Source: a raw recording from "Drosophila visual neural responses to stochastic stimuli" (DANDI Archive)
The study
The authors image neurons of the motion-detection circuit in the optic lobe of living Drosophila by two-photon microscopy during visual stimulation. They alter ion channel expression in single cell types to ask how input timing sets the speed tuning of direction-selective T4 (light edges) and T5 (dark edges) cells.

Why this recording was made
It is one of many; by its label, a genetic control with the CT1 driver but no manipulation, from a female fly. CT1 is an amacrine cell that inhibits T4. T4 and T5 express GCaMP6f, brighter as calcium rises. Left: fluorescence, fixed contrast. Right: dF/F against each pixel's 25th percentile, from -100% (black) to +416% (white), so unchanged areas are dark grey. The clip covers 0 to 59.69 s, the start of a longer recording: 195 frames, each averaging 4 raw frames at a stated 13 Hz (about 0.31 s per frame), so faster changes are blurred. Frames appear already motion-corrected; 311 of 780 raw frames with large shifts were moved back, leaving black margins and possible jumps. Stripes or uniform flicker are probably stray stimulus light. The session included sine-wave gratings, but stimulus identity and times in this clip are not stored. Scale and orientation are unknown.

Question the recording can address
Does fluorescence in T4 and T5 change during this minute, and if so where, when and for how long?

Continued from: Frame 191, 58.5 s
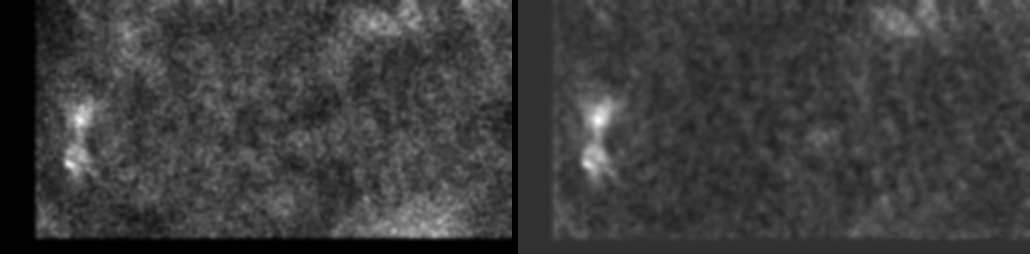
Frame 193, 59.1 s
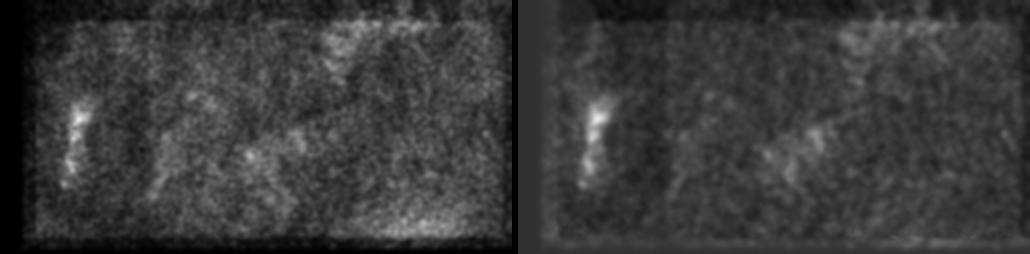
T4 or T5 processes in several separate groups admit calcium in a staggered order as the fifth burst spreads. The upper group strengthens by 58.8 s into a mesh of knots and loops, then weakens by 59.1 s. A small central group, barely above noise at 58.5 s, brightens in place by 58.8 s and by 59.1 s extends into a short diagonal cluster with weaker GCaMP6f. A stimulus reaching different columns or layers in turn would fit, but remains unconfirmed.

The border group is still strong at 59.1 s in nearly the same place, now as a continuous chain of knots. Its tissue is missing at 58.8 s, so the cells could have kept admitting calcium or fired twice.

Parts of the field are again lost to realignment, but the lower bright area and the remaining landmarks stay almost exactly in place, so the rises still read as calcium rather than sideways displacement. Blending of misaligned frames could weaken the upper group and broaden the central one at 59.1 s, and the dim margins are partly blank, not inhibited.

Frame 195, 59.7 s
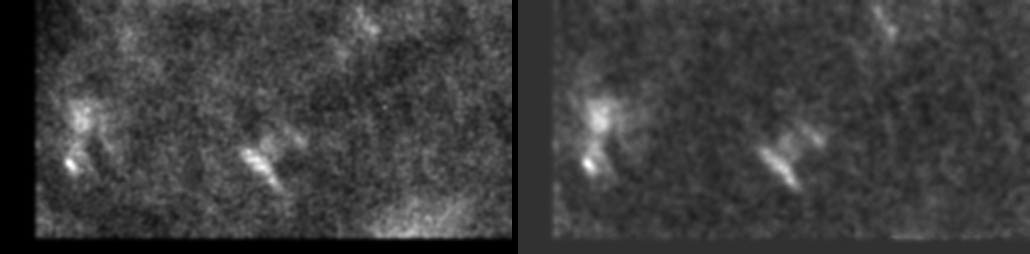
T4 or T5 processes in all three groups are still admitting calcium when the clip ends, although several have begun to recover. At 59.4 s the border group's two knots reach the top of the dF/F scale, the central cluster sharpens into two arms, and a knot in the upper group brightens. The upper group's weakening at 59.1 s therefore was probably largely blending of misaligned frames, which also makes the size of this rise uncertain.

From 59.4 to 59.7 s alignment hardly changes and the lower bright area stays put, so the differences between processes are better evidence for calcium. The border group's upper knot and one central arm dim in place while the lower knot and other arm stay bright; the upper knot gives way to a weaker elongated process. Some cells are probably clearing calcium while neighbours still receive input, as a passing stimulus would cause, though a small depth change remains possible. The end of this fifth burst is not recorded, and without stimulus timing direction selectivity cannot be judged.

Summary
T4 and T5 turn the timing of neighbouring inputs into direction-selective signals. From other work, preferred motion depolarizes them, opens calcium channels and brightens GCaMP6f. CT1, unmanipulated here, contacts the dendrites of both T4 and T5 [PMC7069908] and supplies part of their inhibition.

The labelled processes spent most of this minute near resting calcium, broken by five local bursts: about 8.6–13.8 s, 24.9–26.2 s, 33.2–36.6 s, a weaker one at 45.5–47.7 s, and one from 58.2 s still under way at 59.7 s. One neurite also fired alone at 43.7–44.0 s. Small groups rose within one or a few averaged frames and usually faded within about a second, as expected when calcium entry stops and clearance takes over. In four bursts activity travelled along a curved row: away from the border group in the first two, toward it in the third and fourth. Quiet periods left no lasting elevation. Blank margins accompany much of the activity, but the bright areas, where visible, stay within a small distance, far less than activity travels, so the spread is not displaced tissue.

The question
Yes. Fluorescence changes, in small groups rather than across the neuropil. The main sites are the row that runs from the border group, along the lower margin and beside the dark strip; the border group itself (9.2–12.6, 33.2–36.6 and 58.2–59.7 s); an upper group (first, second and fifth bursts); and a central group in the fifth. Bursts last about 1–5 s; sites on the row usually brighten for under a second, the border group for about three.

The evidence for calcium is strongest where alignment hardly changes: 8.6–11.4 s, the onsets at 33.2 and 58.2 s, the 43.7 s transient and 59.4–59.7 s. The fourth burst is weakest. Small focus changes remain possible. Three of five other flies from the same dataset show bursts at nearly the same times, with travel reversing between the second and third, and a fourth shows bursts at similar times; one shows little. A shared visual stimulus is therefore the likeliest cause, although its identity is not stored. T4 cannot be separated from T5, brief events may be missed, and direction selectivity cannot be judged.

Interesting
1. Travel along the row reverses: one way at 12.0–13.5 and 24.9–25.5 s, the other at 33.5–35.4 and 45.8–47.4 s. Speed over the same stretch is similar each way (about 0.9 s in the first, third and fourth bursts). It probably maps a stimulus moving in opposite directions onto neighbouring columns. Sure of the order, fairly sure of the cause. Test: align to stimulus records and compare subtypes with opposite preferred directions.

2. The border group fires in the first, third and fifth bursts, in nearly the same place and as two knots joined by a neck, and outlasts its neighbours. It could be the same cells with prolonged input, or another layer. Sure it recurs, unsure why it lasts. Test: map its receptive field and direction preference, and label T4 and T5 separately.

3. Large realignments cluster in the bursts, although landmarks hardly move, and several onsets come before them. Bright active processes probably mislead the alignment, though a stimulated fly may also move. Fairly sure the activity does not result from the shifts. Test: register on a calcium-independent red marker and record behaviour.

